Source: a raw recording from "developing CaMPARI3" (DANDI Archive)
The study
CaMPARI is a fluorescent calcium sensor that violet light converts permanently from green to red while calcium is high. Its fluorescence also dims reversibly when it binds calcium, the opposite sign to GCaMP. To develop CaMPARI3, the authors expressed CaMPARI1 and candidate variants in mice with viral vectors and compared them by two-photon imaging of the living visual cortex.

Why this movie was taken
It is one of many recordings comparing variants. Here, CaMPARI1 variant 9, delivered by retro-orbital injection of a PHP.N-capsid virus; living mouse phpV9-6, about 130 µm deep, 950 nm excitation, during visual stimulation (type and timing not stored). Left: fluorescence (calcium rise = darker). Right: same area, fall below each pixel's 85th percentile in the clip, in noise units (dimming = white). 150 frames, 0.4 s apart (12 raw frames averaged), 0 to 59.6 s, from within a longer recording. Crop of about a third of the field's width, enlarged 2-fold, smoothed in time and space; crop and excerpt were placed using the authors' traces, so not a random sample. Motion and bleaching uncorrected; faint flickering mottle is noise, and movement, bleaching, stray light or vessel shadows can also show. Scale not recorded; no structures labelled.

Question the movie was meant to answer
Does the sensor's fluorescence change during the recording, and if so where, when and how reversibly?

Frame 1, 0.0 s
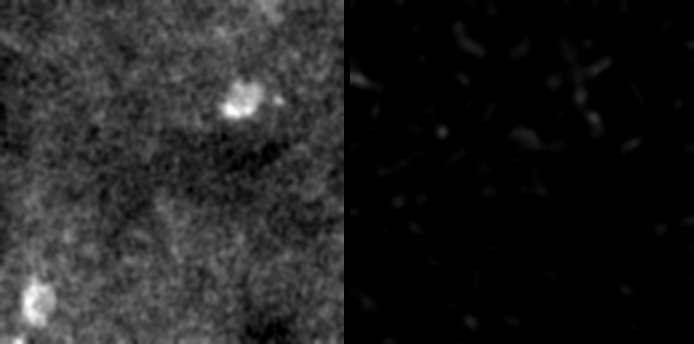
The tissue is living mouse visual cortex about 130 µm down, probably at the layer 1 to layer 2/3 border. The two compact bright bodies are most likely neuronal somata filled with CaMPARI1 variant 9. One has a duller centre, as expected if the sensor is kept out of the nucleus; the other has a small bright spot beside it, perhaps a process crossing the plane. The grainy haze between them is probably neuropil, meaning dendrites and axons too fine to resolve, and the darker patches may be blood vessels or their shadows.

When a cortical neuron fires, voltage-gated channels admit calcium, which pumps, exchangers and buffers clear over roughly a second or less after a brief burst. Calcium binding dims this sensor, so activity should appear as a reversible loss of fluorescence. Visual stimulation tests whether these cells and their processes show such dips; red conversion would need violet light and is not what is being read here.

Both somata are bright now and the dimming map is nearly empty, with only faint scattered flecks at noise level. That fits low, resting calcium, though each pixel is judged against its own brighter moments in the clip, so a steadily raised level would go unseen.

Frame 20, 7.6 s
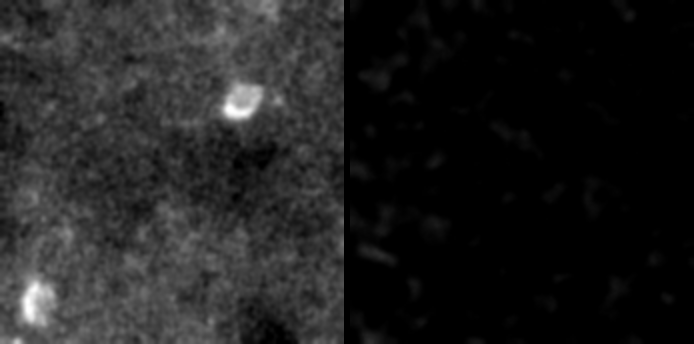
Both neurons appear to stay at or near resting calcium through these 7.6 s. Their somata hold their brightness, and the dimming map shows only weak flecks that change place from frame to frame. A few fall on or near the upper soma in the first 4 s, but they are no stronger than those in the neuropil and do not build into a dip. If visual stimuli were shown in this interval, they drove no detectable response in either cell. Sparse firing is common in upper-layer visual cortex, so this silence is plausible, but the dip from one or two spikes could be lost in noise and in the 0.4 s averaging.

Both somata now show a bright rim around a duller centre, where earlier only one clearly did. This supports sensor filling the cytoplasm and being largely kept out of the nucleus. The rim probably looks clearer because of lower noise or a slight focus shift, not because sensor moved within the cell.

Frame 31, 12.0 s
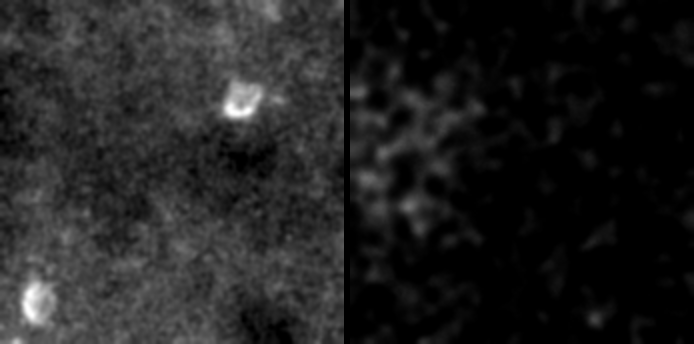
A patch of neuropil above the lower neuron and to the left of the upper one is losing fluorescence, the first change here that builds instead of flickering. Connected dimming appears there from about 9.2 to 9.6 s and is clearest at 12.0 s, while most of the field stays at noise level. Both somata keep their brightness and rims, so neither cell shows a detectable calcium rise.

One reading is that many fine dendrites and axons, some belonging to cells outside the plane, are gaining calcium together, as neuropil does in visual cortex when its inputs are active. The slow build, over about 3 s, fits a blood-vessel effect at least as well: active cortex dilates its vessels within seconds, and a widening vessel above the plane would absorb more light and shade a broad patch. Tissue movement could also contribute. The mottling within the patch is probably noise, not individual processes. No recovery is visible yet, so reversibility is open.

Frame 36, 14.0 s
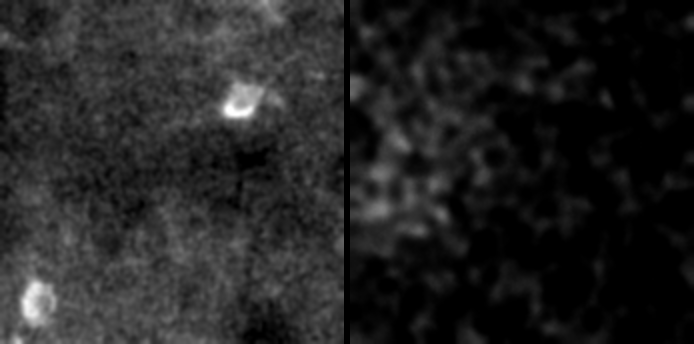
The neuropil patch keeps losing fluorescence and widens, with no recovery yet about 5 s after onset. At its core, near the left edge above the lower neuron, the loss is about half as deep again at 14.0 s as at 12.0 s, and weak dimming now reaches up and across toward the upper neuron.

Calcium in dendrites and axons could do this only if it kept entering, for instance during a long stimulus. Slow sensor kinetics would prolong such a signal: purified CaMPARI1 releases calcium with a time constant of about 3 s (PMC6202339), though the rate for variant 9 is not given. That would delay recovery but would not by itself deepen the loss. A slowly changing shadow from a vessel above the plane, or from something else in the light path, would also give a broad, soft-edged loss that grows like this.

Both somata hold their brightness, place and outline within noise, so there is still no detectable calcium rise in either cell and no clear sign of tissue movement. The faint line beside the upper soma is too weak to read as a change of plane.

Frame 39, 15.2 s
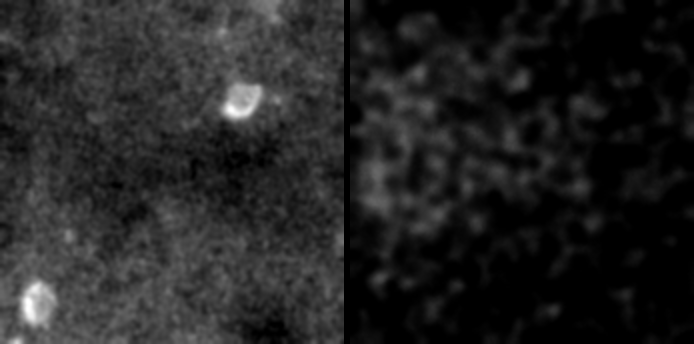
The neuropil patch begins to recover at its core while weak dimming spreads sideways. The strongest part, near the left edge above the lower neuron, is deepest at 14.4 to 14.8 s and then fades by 15.2 s. Meanwhile, faint dimming reaches further toward the tissue below the upper neuron. This is the first hint of reversibility, though only partial and over less than a second.

Calcium clearing from one set of dendrites and axons while others become active could do this. A shadow passing over the tissue fits at least as well, because the leading side darkens as the trailing side brightens and the new dimming runs on into the dark band below the upper neuron. Movement of the tissue itself is less supported: both somata keep their place and outline within noise.

The lower soma holds its brightness. The upper one is about 2% down at 15.2 s, close to its usual fluctuation, so neither neuron shows a clear calcium rise.

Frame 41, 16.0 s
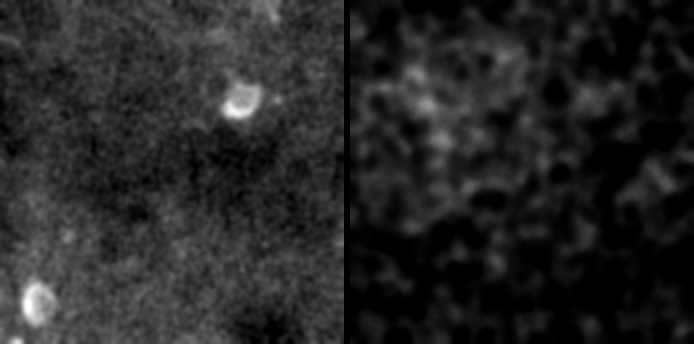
The dimming continues to move across the neuropil instead of simply clearing. The former core near the left edge keeps recovering, while tissue higher up, to the left of the upper neuron, dims further through 15.6 and 16.0 s. Local recovery is therefore real, but the field as a whole has not returned to baseline. Successive groups of dendrites and axons could be gaining and losing calcium, but activity usually crosses cortex much faster than this. A shadow moving over the tissue probably fits better.

Weak dimming now also lies over the upper soma, which is about 4% below its earlier brightness at 16.0 s. A small calcium rise is possible, but the neuropil around the cell starts to dim at the same time, so the leading edge of the moving patch may simply be reaching it. The soma keeps its place and outline within noise. The lower neuron, which lies outside the patch, shows no matching dip.

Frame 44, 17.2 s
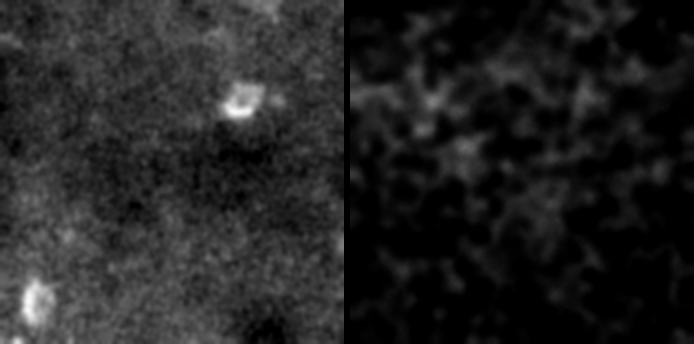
The dimmed patch is moving on rather than clearing from the whole field. Neuropil at its original core, near the left edge, is almost recovered by 17.2 s, about 8 s after the loss began. A weaker band still lies higher up, to the left of the upper neuron, and extends across the middle of the field. The loss is therefore reversible where the patch has been, which rules out bleaching as its main cause there. Calcium clearing from dendrites and axons after sustained input would look like this locally, but so would a shadow sliding off the tissue.

The upper soma stays about 4 to 5% below its earlier brightness, with compact dimming that holds through 16.8 s and weakens slightly at 17.2 s. A modest calcium rise is possible. However, the neuropil round the cell is about 2% down over the same frames, so the signal is not clearly confined to the cell. The lower neuron shows no matching dip, but the patch has not covered it, so the two cells cannot yet be compared.

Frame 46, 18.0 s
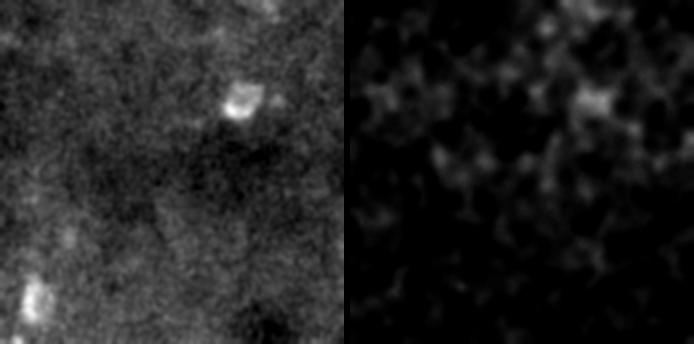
The moving patch of dimming now reaches the upper neuron. Compact dimming over its soma grows at 17.6 s and again at 18.0 s, when it is the brightest feature in the dimming map and about as wide as the cell body. The neuropil round it and above it darkens in step, while neuropil further left recovers.

Calcium entering during a run of spikes could add to the somatic loss, although the spikes themselves are not seen. But one broad shadow would dim soma and neuropil by the same fraction, and a bright soma would then stand out most because it has more light to lose. Recovery on the left does not argue against this, since the patch has been travelling in that direction since about 14 s.

The lower neuron shows no matching dip. It lies outside the patch's path, so its steadiness does not separate calcium from a shadow. The upper soma keeps its place and outline within noise, and its recovery is not yet visible.

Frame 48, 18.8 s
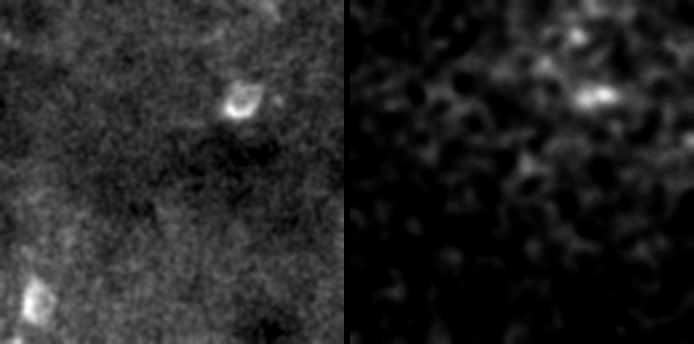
The upper neuron's soma dims further over these 0.8 s, and so does the neuropil around it, by about 4% at 18.8 s. The moving patch now covers the tissue above, beside and below the cell, so the change is not confined to the soma.

The somatic loss is uneven. By 18.8 s the upper half is about 9% below its earlier brightness and the lower rim about 4%. Calcium entering during a run of spikes should spread through a soma's cytoplasm well within 0.4 s and dim the whole rim. A shadow with an uneven edge could darken one side first, and a slight tilt of the tissue remains possible, although the cell keeps its place and overall outline within noise.

A calcium rise on top of the passing dimming is not excluded. The lower neuron, outside the patch, shows no matching dip, and the upper soma has not begun to recover.

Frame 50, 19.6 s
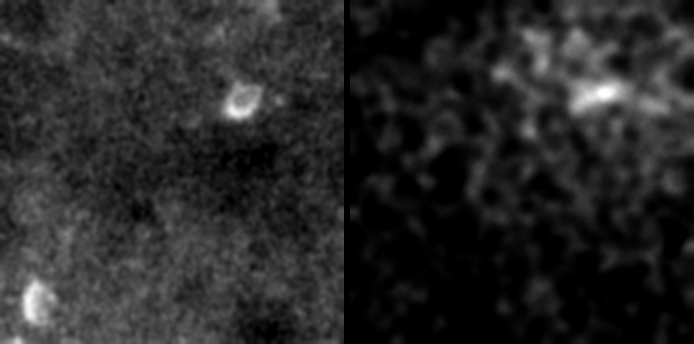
The upper neuron's soma keeps dimming while the neuropil round it reaches its own deepest loss, about 5% by 19.6 s. Through 19.2 and 19.6 s the somatic dimming stays strongest across the upper half and lengthens into a slanted band that reaches down the cell's left edge, while the bright lower rim loses less. Calcium could stay raised for these 2 s if spiking continued, and a sensor as slow to release calcium as CaMPARI1 would prolong the signal. But calcium should not remain along one edge of a soma, and it need not fall in step with so much surrounding tissue. A passing, uneven shadow explains both more simply.

A fainter strip of dimming also appears beyond the small spot beside this cell. It could be a dendrite gaining calcium, but no continuous process is visible there, and the surrounding neuropil dims in patches at the same time.

The lower neuron shows no matching dip, and its crescent-like outline is unchanged within noise. Neither cell gives clear evidence of movement.

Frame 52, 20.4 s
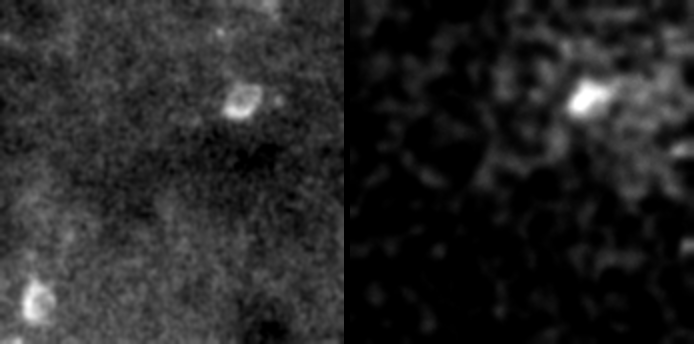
The upper neuron nears its deepest loss, with the whole soma now affected: at 20.4 s it is about 10% below its earlier recorded brightness. At 20.0 s the dimming is still a slanted band along the upper half and left edge. By 20.4 s it is thicker, filling the cell's left and centre and reaching the lower-left rim, while the cell keeps its place and outline. Further spiking could be adding calcium faster than pumps and exchangers remove it.

The surrounding neuropil is at or near its own deepest loss too. Its fall is about 5% of recorded brightness, but that brightness includes an unknown dark level, which masks more of the change in dim neuropil than in a bright soma. A shadow taking roughly a sixth of the light from both could therefore produce most of the difference.

The neuropil above and to the left of the upper cell quietens, while diffuse dimming spreads to its right and below, as the patch moves on. The possible dendrite-like strip dissolves into this haze, so it no longer supports a signal in a single process. The lower neuron shows no dip, and somatic recovery has not begun.

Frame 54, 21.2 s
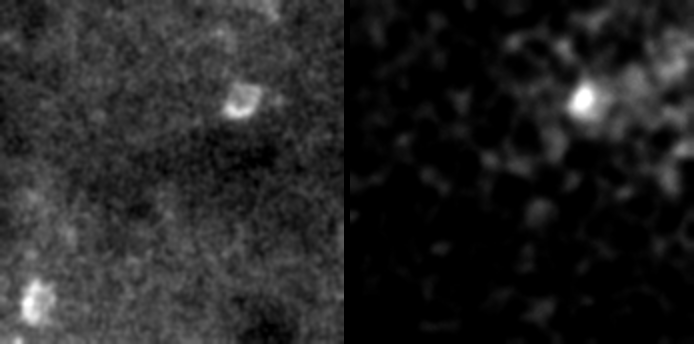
The upper neuron passes its deepest loss at about 20.8 s and begins to recover, but only in part of its soma. The upper-right arm of the dimming fades through 20.8 s and is nearly gone from the map by 21.2 s. The left and central part stays strongly dimmed, with a weaker halo over the lower right. The patch is meanwhile leaving the neuropil on the cell's left but still covers the tissue to its right.

A shadow crossing in that direction should leave the left side of the soma first, so this order does not fit a simple moving edge. Calcium being cleared should instead brighten the whole cytoplasm together. An uneven shadow, a slight tilt or some remaining calcium could each contribute.

The size of the loss does fit a shadow. The soma's brightness above its surroundings is down by about a sixth, and the fine fixed texture of the neuropil nearby has faded by about the same fraction. The lower neuron still shows no dip.

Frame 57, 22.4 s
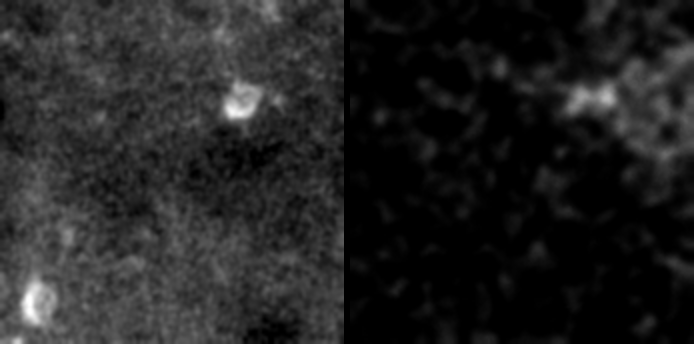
The upper neuron regains a little under half of its lost fluorescence over these frames and is still about 6% below its earlier brightness at 22.4 s. The strong core of dimming shrinks at 21.6 s, weakens at 22.0 s and by 22.4 s leaves two patches across the upper soma, while the lower rim is brighter again. The dip is therefore reversible at least in part, so bleaching is not its main cause.

This pace does not identify the cause. CaMPARI1 releases calcium with a time constant of about 3 s in purified protein (PMC6202339), so a cell could recover this slowly after spiking stops if variant 9 is similar. But the neuropil round the cell brightens over the same seconds, as it would when a shadow moves off. A patch at the upper right of the soma also strengthens slightly while the core fades, which is not what uniform clearance predicts.

The neuropil to the right of the upper cell stays dimmed, since the patch now lies mainly there. The lower neuron keeps its brightness and its crescent-like outline.

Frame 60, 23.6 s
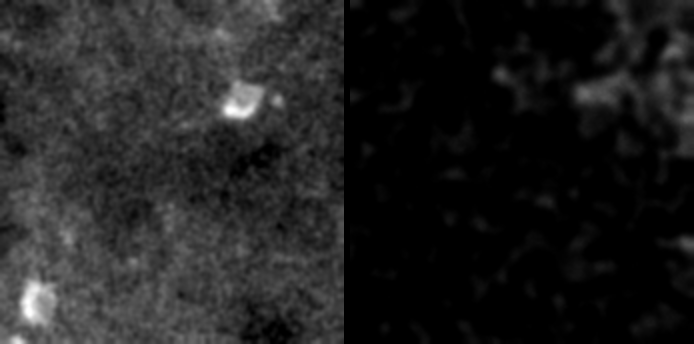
The upper neuron's soma returns close to its bright level, about 3% below it at 23.6 s. The patch at its upper right lags, holding through 22.8 s after the left one has already weakened. Both then fade into a faint band across the upper half by 23.6 s, while the lower rim stays bright. A slow decline fits calcium being released by the sensor as spiking tails off, but the two sides of one small soma should not clear at different times. The remaining band also runs past the cell's upper-right edge into neuropil, so a shadow probably accounts for at least part of it.

The neuropil to the right begins to recover too, with its dimming retreating toward the field's edge. The soma thus brightens as the patch that crossed the field from the left is leaving on the right. The small spot beside the soma and the faint line at its lower left vary no more than noise allows, so they do not show a change of plane. The lower neuron still shows no dip.

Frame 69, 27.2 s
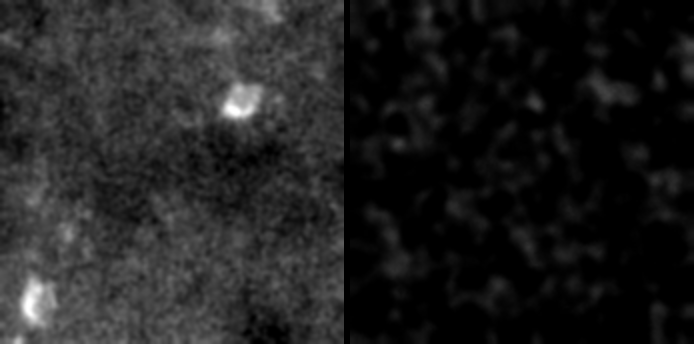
The upper neuron finishes its recovery and returns to apparent resting calcium, so its dip is reversible to within noise. The band left across its upper half weakens at 24.0 s, and at 24.8 s a faint ring of dimming lies over the soma. By 25.6 s the ring is gone and the cell has an almost complete bright rim. A ring is what calcium in the cytoplasm around a sensor-poor nucleus should produce, but an even shadow would do the same, because the bright rim has the most light to lose.

The neuropil to the right largely clears by 24.8 to 25.6 s, close to the soma's return. Across the whole episode the soma was more than half dimmed from about 17.6 to 23.2 s, nearly the same span as the neuropil on either side of it. That shared timing favours one cause covering both, such as a passing shadow, over spiking in this cell alone.

At 27.2 s weak dimming reappears from the soma's upper edge to the small spot beside it, barely above the flecks elsewhere. The lower neuron shows no dip.

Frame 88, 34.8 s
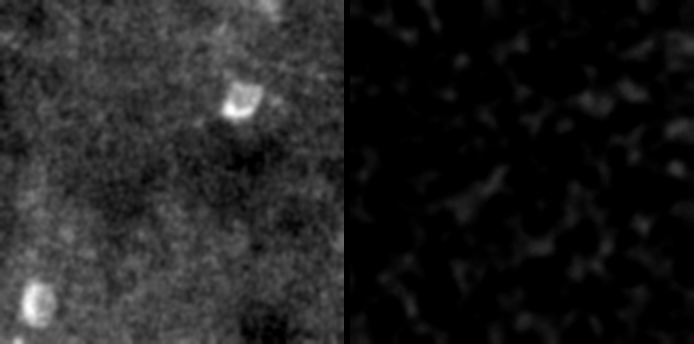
Both neurons and the surrounding neuropil stay at or near apparent resting calcium through these 7.6 s. The dimming map holds only weak flecks that change place, and none builds into a dip, though a brief, small one could be missed. The faint dimming that ran from the upper soma to the small spot beside it at 27.2 s does not develop, so that was probably noise. Faint dimming over the upper soma at 34.4 to 34.8 s is no stronger.

The quiet stretch helps to judge the earlier episode. The upper soma now fluctuates by only 1 to 2%, far less than its fall of about 10% near 20 s, so that loss was not noise. But no broad patch crosses the neuropil in this time either. The cell and its surroundings were dim together and are now steady together, so the quiet does not favour calcium over a passing shadow. The outlines of both somata stay the same within noise, with no clear sign of movement.

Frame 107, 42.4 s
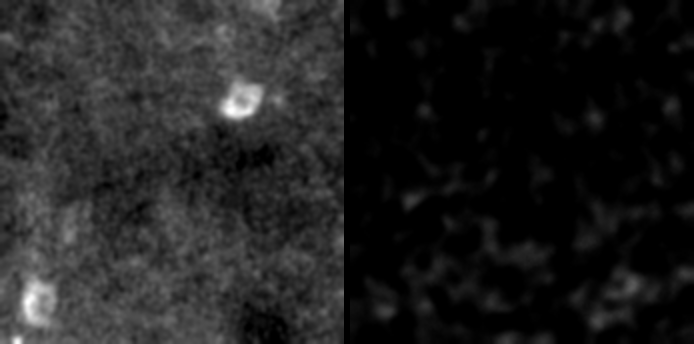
Both neurons stay at apparent resting calcium for another 7.6 s. The faint dimming over the upper soma at 34.8 s is gone by 36.0 s, and the single fleck at its lower edge at 42.4 s is no stronger than those in the neuropil. The cell has shown no second dip since recovering, so if the stimulus repeated in this time, it drove no response like the loss near 20 s.

The neuropil in the lower half, between the lower neuron and the dark patch to its right, may be starting to change. Weak dimming clusters there at 40.0 s, thins at 41.2 s and returns at 42.4 s, strongest beside that patch. The loss is only about 1%. Scattered dendrites and axons gaining calcium, a shadow from a possible vessel at the patch, or slow drift could each cause this, but it is still close to noise.

The upper soma keeps its bright rim and duller centre, and neither cell moves measurably.

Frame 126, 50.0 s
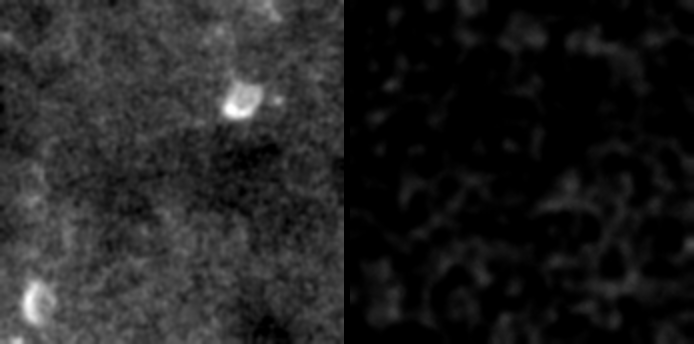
A small patch of neuropil well above the upper neuron loses fluorescence twice, while both neurons remain at apparent resting calcium. It dims by about 5% at 43.2 to 44.4 s, recovers by about 46.8 s, dims again from 48.0 to 49.2 s and partly recovers by 50.0 s. The patch is about as wide as the soma, so this could be calcium entering a local group of dendrites or axons. It lies over slightly brighter neuropil, though, where a small drift or noise would also show most.

The change suspected at 42.4 s in the lower half does not build. Its flecks shift and thin, the map is nearly empty at 46.4 to 47.6 s, and weak mottle then returns over much of the field at 48.8 and 50.0 s without a fixed pattern.

The dimming map stays dark over the upper soma, so about 25 s have passed since its recovery without a second clear dip. The lower soma is a few percent dimmer than at the start, through a slow decline rather than a dip. Bleaching, slow drift or a gradual calcium change could each cause that.

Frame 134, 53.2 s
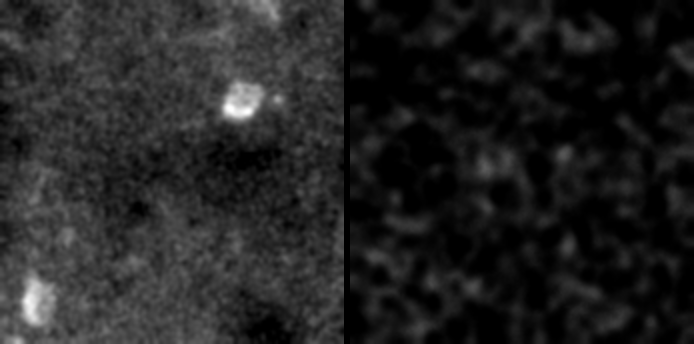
Neither neuron shows a detectable calcium rise over these 3.2 s. Both somata stay bright, and the dimming map over each is no stronger than its surroundings.

The neuropil loses a little fluorescence more widely, about 1.4% across the field. The mottle is sparse through 51.6 s, then thickens by 52.8 s and persists at 53.2 s, with slightly stronger islands between the two cells. Those islands hold for two frames, but smoothing in time makes this weak evidence for local calcium entry. Many weakly active dendrites and axons could lower the signal broadly. A slight fall in overall brightness, from a shadow, bleaching or a small drift, would also push scattered noisy pixels below their own high baseline and probably explains it better. Recovery would argue against bleaching.

The small patch of neuropil above the upper neuron, which dimmed near 44 and 48.5 s, dims again from about 52.4 s. Its return to the same place makes it a better candidate for a local change than the mottle, though its cause stays open. The somata's outlines do not change beyond noise.

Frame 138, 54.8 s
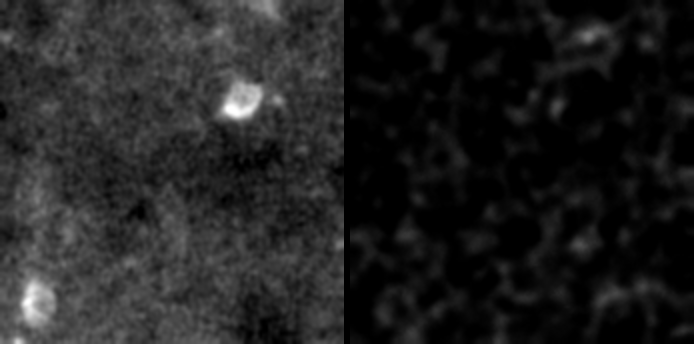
The neuropil recovers more than half of the slight, widespread loss seen at 53.2 s, while neither neuron shows a detectable calcium rise. The mottle thins through 54.0 s, and the islands between the two cells break up by 54.4 s. This quick return argues against bleaching, which the last note allowed as a cause. A brief shadow, a small drift or noise remains likelier than many dendrites and axons clearing calcium together, because the loss had no stable pattern.

One small patch of neuropil well above the upper neuron stays dimmed from 54.0 to 54.8 s as its surroundings clear, at about 6% below its brightness of half a minute earlier. It is the same place that dimmed near 44, 48.5 and 53 s, so noise alone is an unlikely explanation. Calcium repeatedly entering a local group of processes is possible. A slow drift that moves slightly brighter tissue out of the plane could also make it flicker there.

Both somata keep their place and outline within noise.

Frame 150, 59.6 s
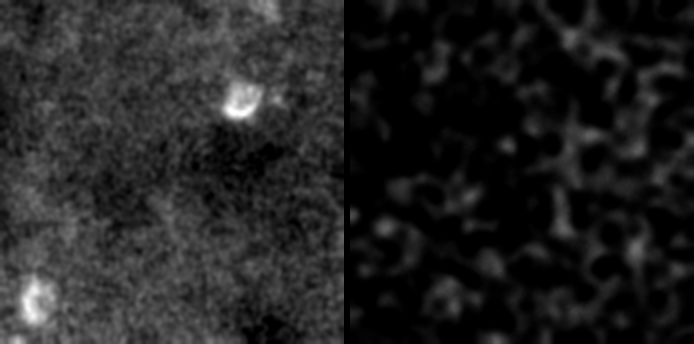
Both neurons end the clip at apparent resting calcium, with no dip above the surrounding flicker. The upper soma reaches its brightest near 56 s. The small neuropil patch above it weakens at 55.6 s, clears by 57.6 to 58.0 s and dims again at 58.8 to 59.6 s. Its repeated return to one place hints at a local change, but calcium entry cannot be told from drift. A faint line at the upper soma's lower left, clearest at 57.6 to 58.8 s, is probably a dendrite close to the noise limit.

The neuropil mottle strengthens at 59.6 s, mainly below and to the right of the upper neuron, but no later frame can test its recovery. It could be noise, as smoothing has fewer frames to average at the clip's end.

Over the minute, the main event was one broad patch of dimming that crossed the neuropil from about 9 to 25 s. The upper soma dipped from about 16 to 25 s as the patch passed over it and lost about the same fraction of its light, so a passing shadow explains most of that dip. A small calcium rise within it is neither shown nor excluded. The lower neuron, outside the patch, never showed a clear dip.

